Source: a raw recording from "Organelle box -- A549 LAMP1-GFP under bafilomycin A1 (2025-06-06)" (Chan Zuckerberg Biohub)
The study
Live uninfected A549 human lung adenocarcinoma cells, GFP-tagged at the endogenous LAMP1 gene (a lysosome marker), were given bafilomycin A1 (5 or 50 nM), which blocks lysosomal acidification, or the vehicle DMSO, 3 h or 20 h before the first frame. Each of the six conditions has nine fields.

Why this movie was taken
It is one vehicle-control field (DMSO, 3 h before the first frame), one of many recordings made to compare lysosomes with and without the drug. It was not chosen for what it shows. Top left, LAMP1-GFP; top right, brightfield, one plane; bottom left, nuclear stain; bottom right, merge with GFP green and nuclei magenta. Only four frames, at 3, 4.65, 5.65 and 6.65 h after treatment; 0.349 µm per pixel. Spinning-disk confocal. GFP is a maximum projection that may not span the cells' whole depth. Fluorescence is reduced in size and shown at fixed contrast with gamma 0.7; the brightest parts can saturate. Bleaching, drift and focus are uncorrected. Cells can move, divide or detach unseen between frames, and fields of one well may overlap.

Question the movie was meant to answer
In cells given vehicle alone, how do the LAMP1-GFP signal, the nuclei and the cells look at each time point, and does anything change between them?

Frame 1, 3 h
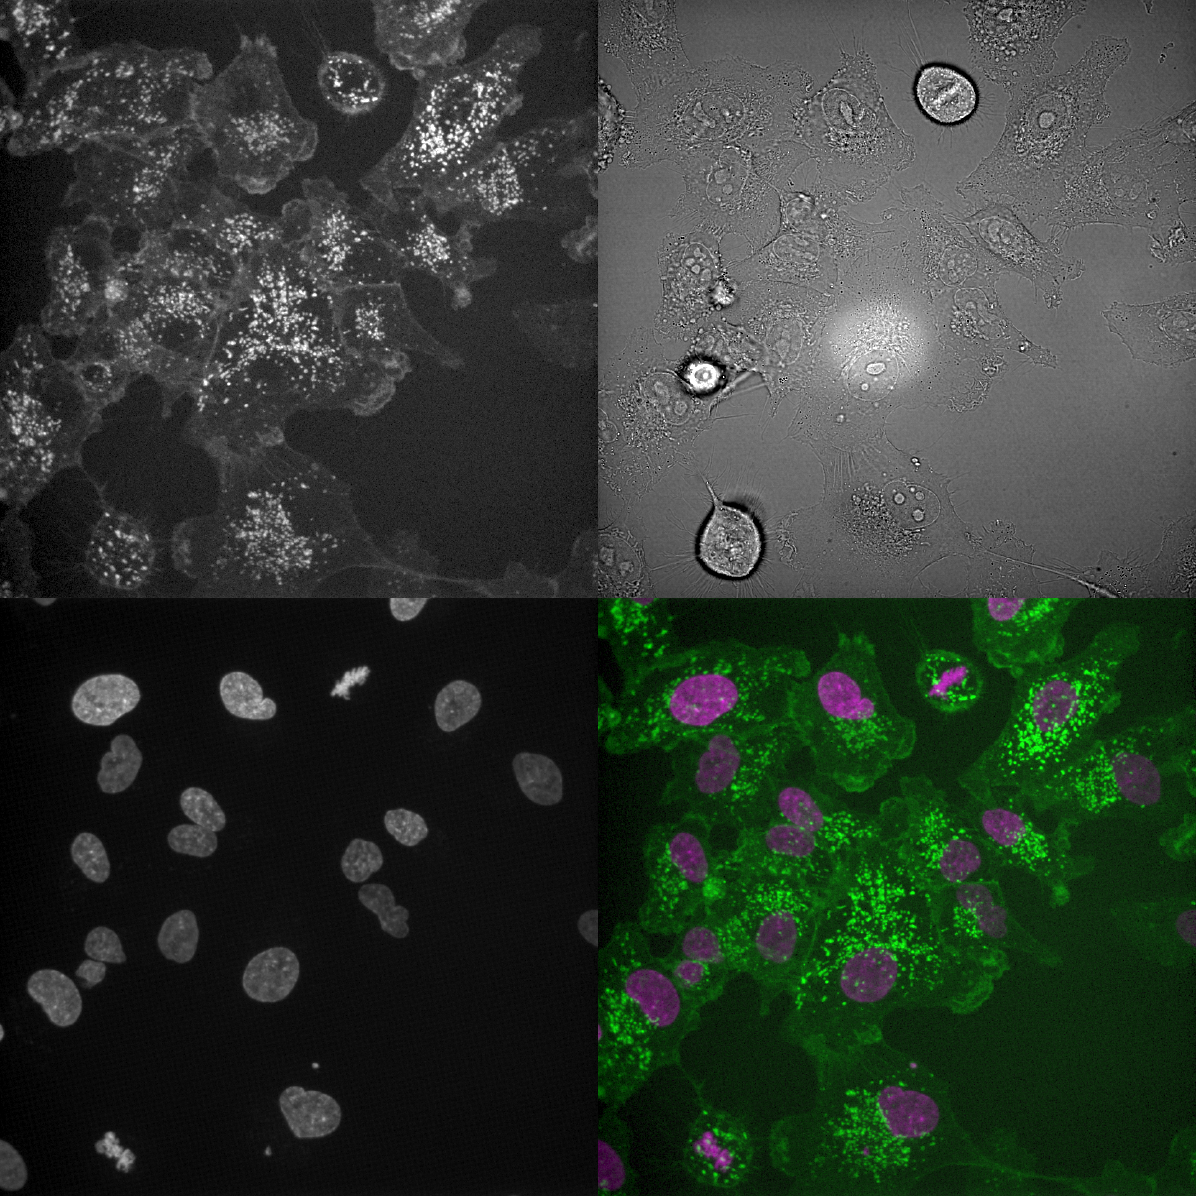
These A549 lung adenocarcinoma cells carry GFP on their own LAMP1, an abundant glycoprotein of late endosome and lysosome membranes. Lysosomes normally hold a V-ATPase that pumps protons inward, and the acid lumen lets hydrolases digest endocytic and autophagic cargo. Bafilomycin blocks that pump elsewhere in the experiment; these cells received only DMSO, so they set the baseline. LAMP1-GFP shows where lysosomal membrane is and how much there is, but does not measure pH.

At 3 h most cells are spread and in interphase, with many separate LAMP1 puncta gathered beside the nucleus and fewer toward the edges. In other cells, dynein and kinesin motors on microtubules set this distribution. Fainter LAMP1 signal outlines cell margins and ruffles, probably the small pool that passes through the plasma membrane. Puncta density varies widely between cells, and several nuclei are lobed, so single cells make poor baselines.

The population is cycling: two cells have rounded up with condensed chromosomes. The upper one has an edge-on plate consistent with metaphase, with its lysosomes around the periphery, away from the chromosomes; the lower one's chromosomes are less evenly aligned, perhaps still congressing. A small, refractile rounded cell in the cluster may be dying or loosely attached.

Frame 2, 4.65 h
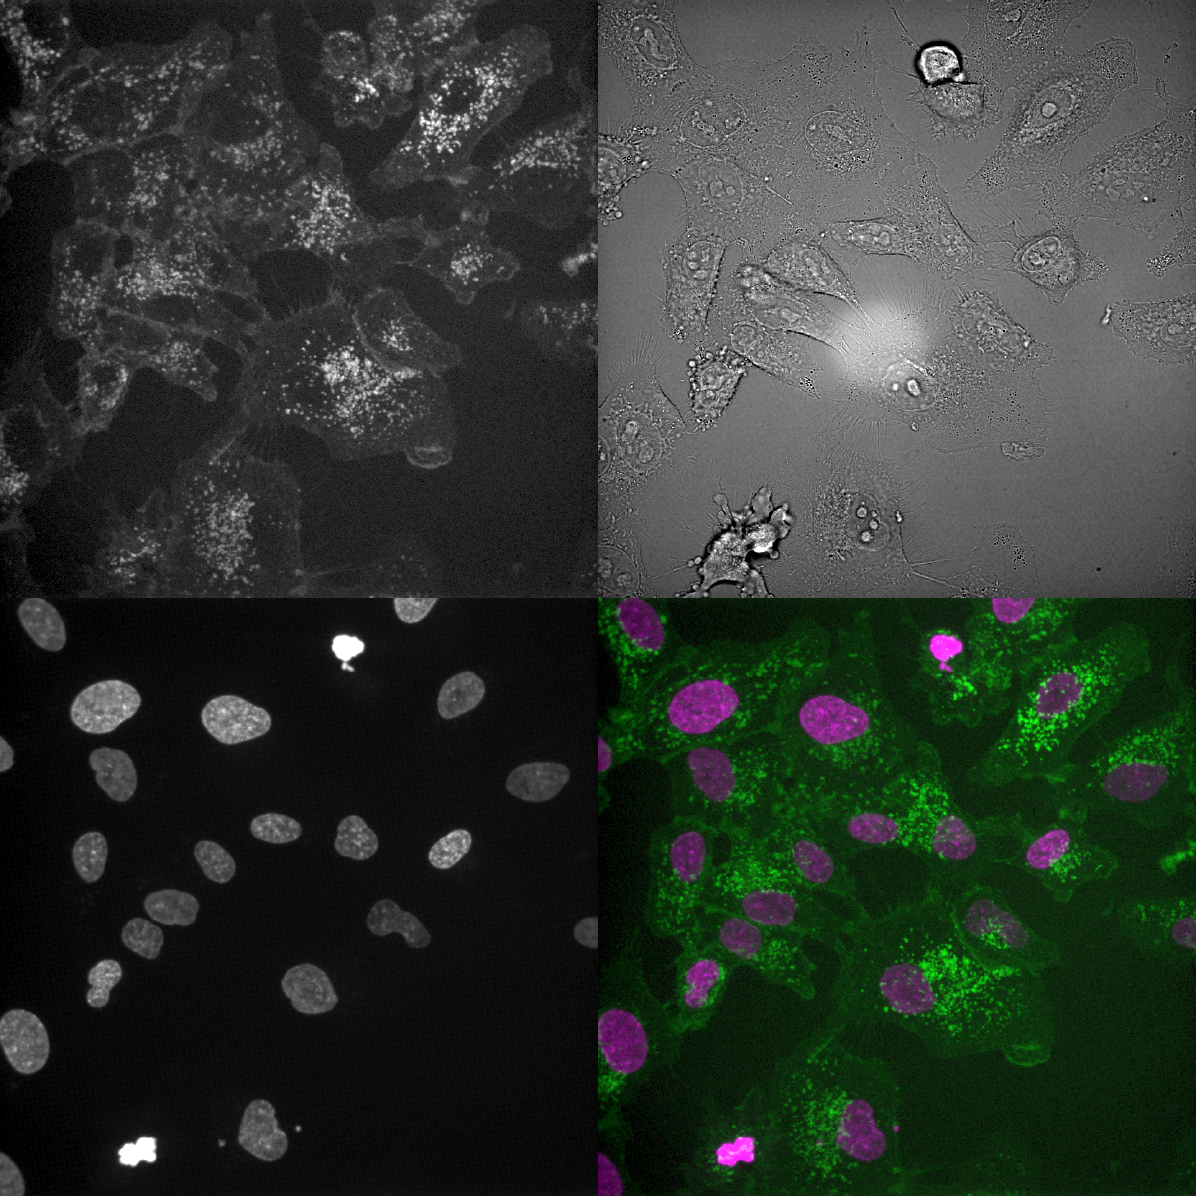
Both cells that were in mitosis have changed shape without segregating their chromosomes normally. The upper cell is now two parts: a still-rounded body holding nearly all the chromatin as one compact, saturated mass, and a flatter, spread part that carries much of the LAMP1 but no visible nucleus, with small chromatin fragments at the junction. The lower cell appears pinched into two strongly blebbing bodies, and its compact, notched chromatin lies across the waist between them. A cleavage furrow closing on chromosomes that had not come apart would explain both pictures, and cells often bleb during cytokinesis. Death during or after mitosis also blebs the surface and compacts chromatin, and the 1.65 h gap hides the order. In other human lines, light on a live DNA dye (SiR-DNA) can produce chromatin bridges that obstruct segregation and cytokinesis [PMC10509460]; the dye here is not named, and spontaneous errors are also possible.

Interphase cells keep intact nuclei and separate, mostly perinuclear LAMP1 puncta while migrating, their nuclei typically displaced by about 6 µm since 3 h. In the large central cell the lysosomes now lie mainly on the side with a ruffling margin. Puncta look dimmer but no less sharp, so bleaching is likelier than defocus. The small rounded cell I thought might be dying has probably spread, as a flatter cell with a lobed, uncondensed nucleus now sits there.

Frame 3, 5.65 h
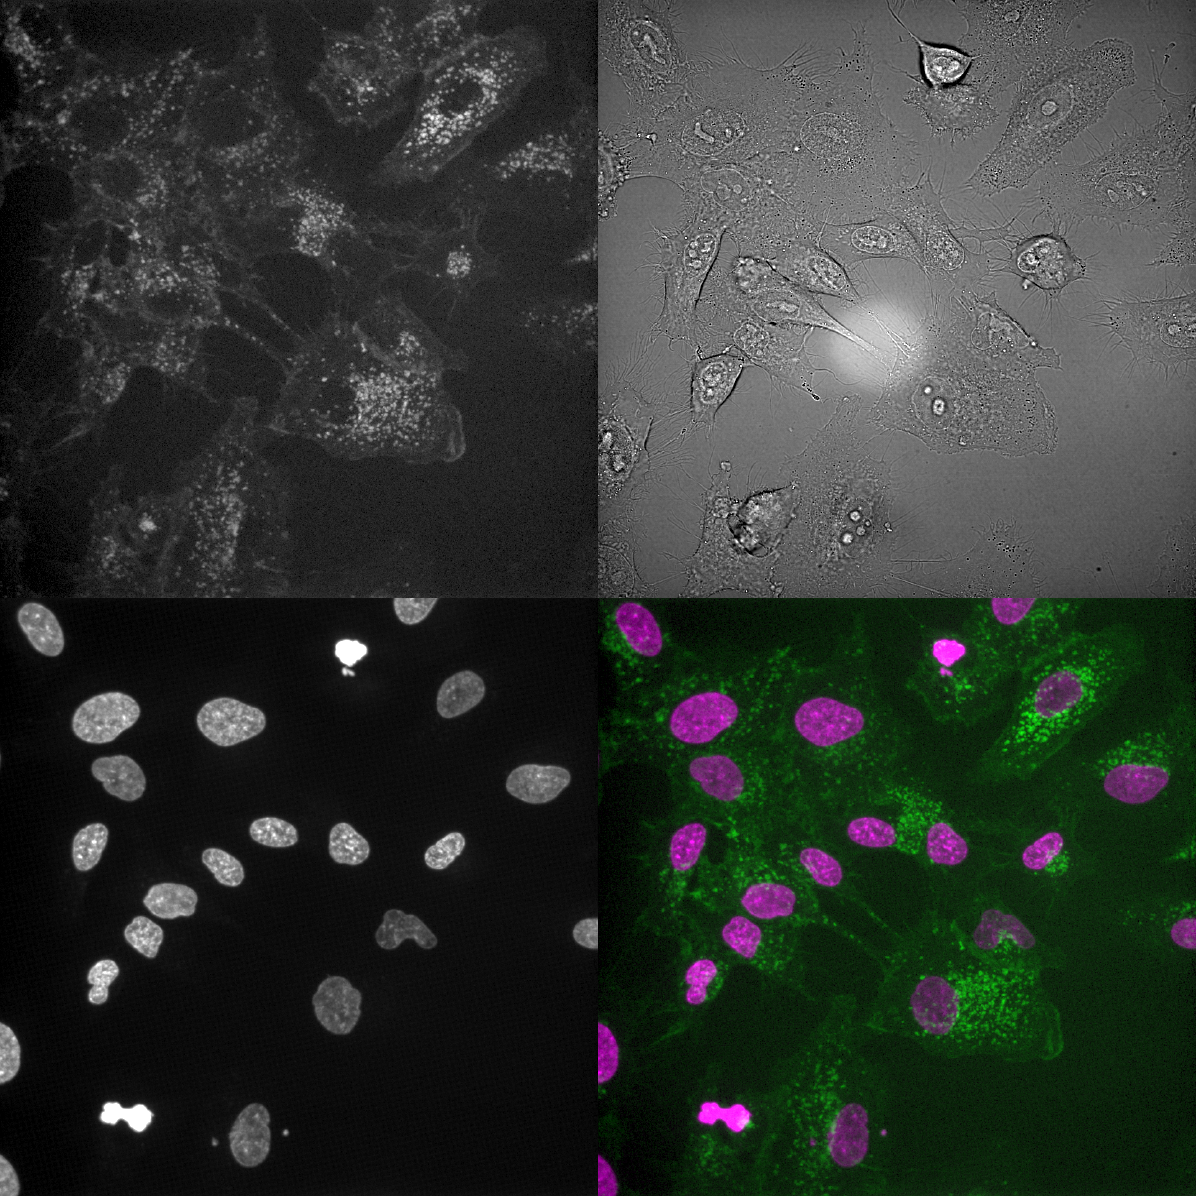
The lower abnormal cell now looks more like a division held up by a chromatin bridge than like simple apoptosis. It has lost most of its blebs; one part has spread flat and the other stays refractile. Its saturated chromatin is drawn into two joined lobes, one in the flat part and one at the edge of the refractile part, and LAMP1 is divided too, as scattered puncta in the flat part and a compact cluster beside the other lobe. Two daughters tied together by unseparated chromosomes would explain this, since the cortex can relax and re-adhere anyway, but no membrane between them is resolved, so one cell that left mitosis without dividing, or a delayed death, remains possible. The upper cell's chromatin mass barely changed, while its rounded body has become angular and still adjoins the LAMP1-containing part that lacks a nucleus. The cytoplasm is shared between two sizeable parts, but the chromatin almost entirely occupies one.

Interphase cells keep discrete puncta, and their nuclei now move more slowly, about 2 µm in this hour. The large central cell is an exception: its nucleus has advanced toward its ruffling margin, lysosomes still ahead of it. A smaller cell to its upper right has contracted, leaving fine processes, and gathered its lysosomes beside the nucleus. The nuclear stain roughly doubles in interphase nuclei, so brightness alone cannot show chromatin condensing; LAMP1 dimming continues without loss of sharpness, as bleaching would produce.

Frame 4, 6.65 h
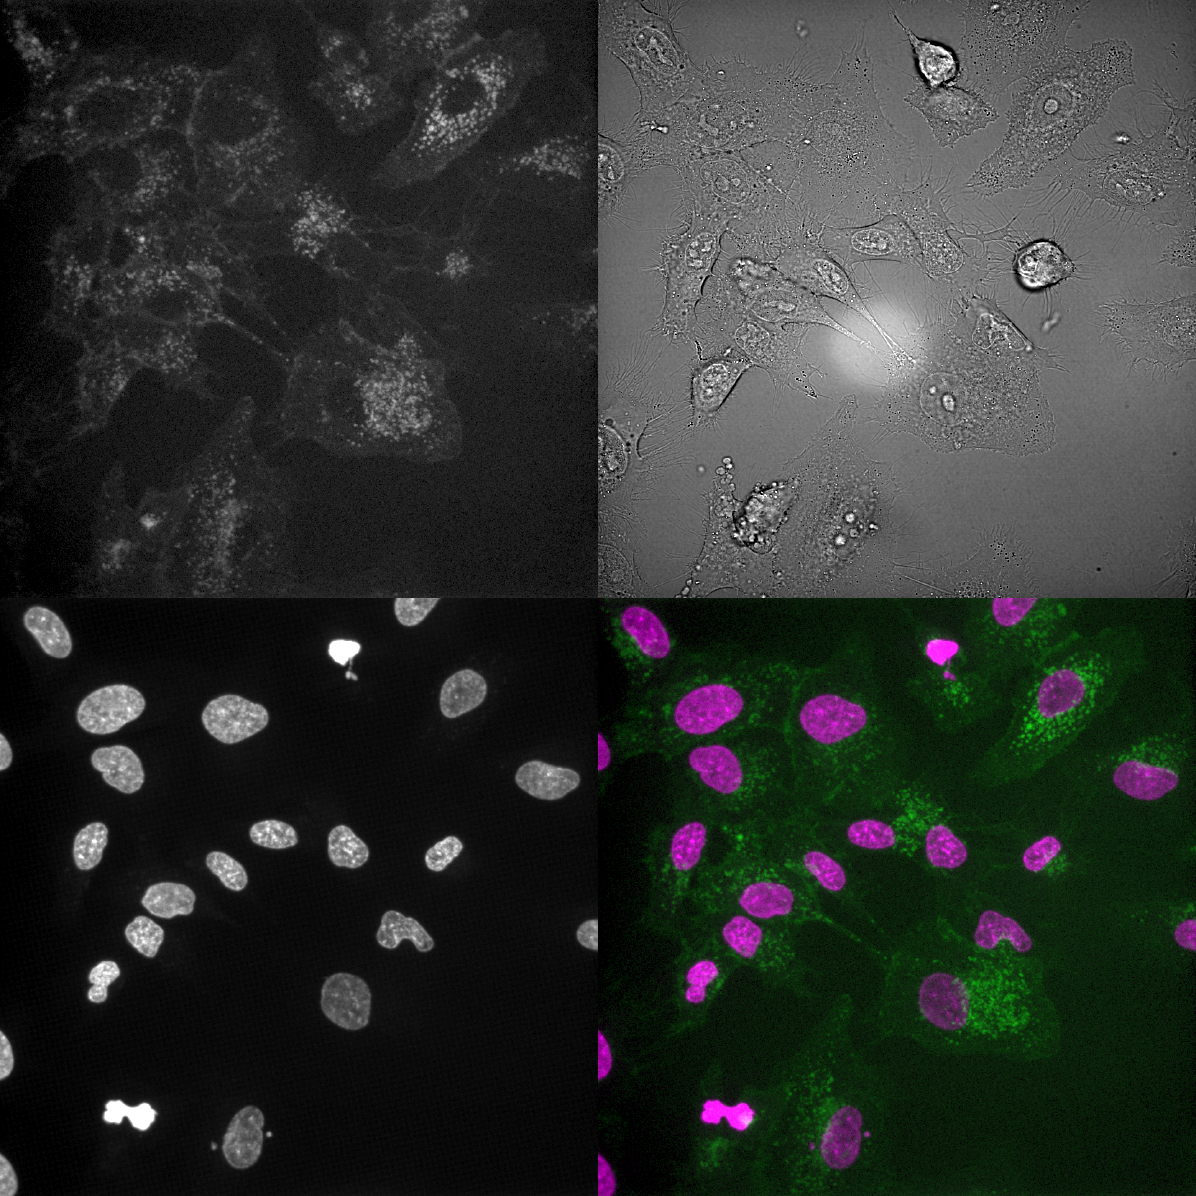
The upper abnormal cell now gives better evidence of a division that went wrong: a thin chromatin thread runs from its saturated mass to the fragments in the neck joining the refractile body to the flatter LAMP1-containing part, which still shows no nucleus. That part has drawn in. Cytokinesis that divided the cytoplasm but left nearly all the chromosomes on one side, with a few trapped in the neck, could explain this, though a dying cell pulling apart could too. The lower pair of bodies keeps two condensed chromatin lobes joined by a bridge, each still with its own LAMP1 group, so the chromatin has neither separated nor decondensed; renewed small blebs on the refractile part and its neighbouring process keep delayed death possible.

The small cell that was contracting has rounded up on retraction fibres. Its nucleus has shrunk with it, from about 150 to 130 µm² in projection over the last hour, but keeps a smooth outline and interphase texture with no metaphase condensation, so weakening adhesion or stress fits better than mitosis, although early mitosis is not excluded. The large central cell has lost its prominent ruffle and its lysosomes are packed more tightly beside the nucleus, probably reflecting weaker protrusion and more inward transport. Elsewhere nuclei move only about 1 µm, and LAMP1 puncta stay discrete and mostly perinuclear, with no consistent enlargement across the vehicle-treated field.

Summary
A549 lysosomes carry LAMP1 in their membranes. In other work, kinesin and dynein balance outward spread against gathering near the nucleus [PMC9452499], and V-ATPase acidifies the lumen; LAMP1-GFP reports position and amount, not pH. At 3 h, interphase cells held many separate, mostly perinuclear LAMP1 puncta, and two rounded cells had condensed chromosomes. By 4.65 h neither of these cells, matched by position, had formed two normal daughter nuclei, and their chromatin stayed compact and saturated through 6.65 h. The lower cell first blebbed, with its chromatin across a waist; by 5.65 h a flat part and a refractile part each held one lobe of a joined chromatin pair and its own LAMP1. The upper became a refractile body with nearly all the chromatin, tethered to a LAMP1-containing part without a nucleus, with a chromatin thread visible at 6.65 h. Cytokinesis on unseparated chromosomes fits both best; slow death remains possible. Neighbouring interphase cells migrated with intact nuclei, more slowly with time. The large central cell packed its lysosomes on one side of its nucleus and lost its ruffle by 6.65 h, while a small cell contracted and rounded.

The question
The movie answers this largely. All four frames show interphase vehicle cells keeping discrete, mostly perinuclear LAMP1 puncta without enlargement: their typical apparent width stays near 1.1 µm. LAMP1-GFP falls by about half from 3 to 6.65 h, without losing sharpness, while the interphase nuclear stain roughly doubles, mostly between 4.65 and 5.65 h. Three other fields of this well, a 20 h vehicle field and a 50 nM bafilomycin field show similar trends, so bleaching and continued dye uptake are the likely causes, and neither trend shows lysosome loss or chromatin change. Interphase nuclei remain intact; the clear nuclear abnormality is in the two cells caught in mitosis, from 4.65 h on. Some cells also contract or lose ruffles. Without untreated cells, nothing here can be attributed to DMSO. In that single bafilomycin field the brightest puncta are brighter, and the broadest broader, than in vehicle fields at 3 h, which suggests but does not establish a drug effect.

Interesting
1. Both mitotic cells fail to segregate their chromosomes normally (3 to 4.65 h). A mitotic cell in the bafilomycin field did split its chromatin in two, yet both masses stayed compact to 6.65 h, so failed decondensation is not unique to these cells. DNA dye with light, which causes anaphase bridges in other human lines [PMC10509460], or spontaneous errors could be responsible. The abnormal outcome is fairly certain, the cause is not. Image chromosomes every 2–3 min with and without dye and at lower light, adding a membrane marker and a caspase reporter.

2. Two small stained bodies accompany the nucleus of the lower spread cell in every frame. One coincides each time with a refractile particle, so it is probably debris or a dye aggregate. The other has no such particle and lies among the lysosomes, so it could be a micronucleus formed before imaging, or DNA or dye inside a lysosome. Confidence is low. Stain for lamin, centromeres and cGAS, and count such bodies in unimaged wells.

3. Nuclear movement slows from about 3.9 to 2.1 to 1.3 µm/h across the three intervals, as retraction fibres become conspicuous. Three other fields of the well slow similarly, so the slowing is fairly certain; the cause is not. The 20 h vehicle field and the bafilomycin field also slow after their first interval, which points to light, dye or handling rather than time in DMSO. Track nuclei at varied light doses, with and without dye.

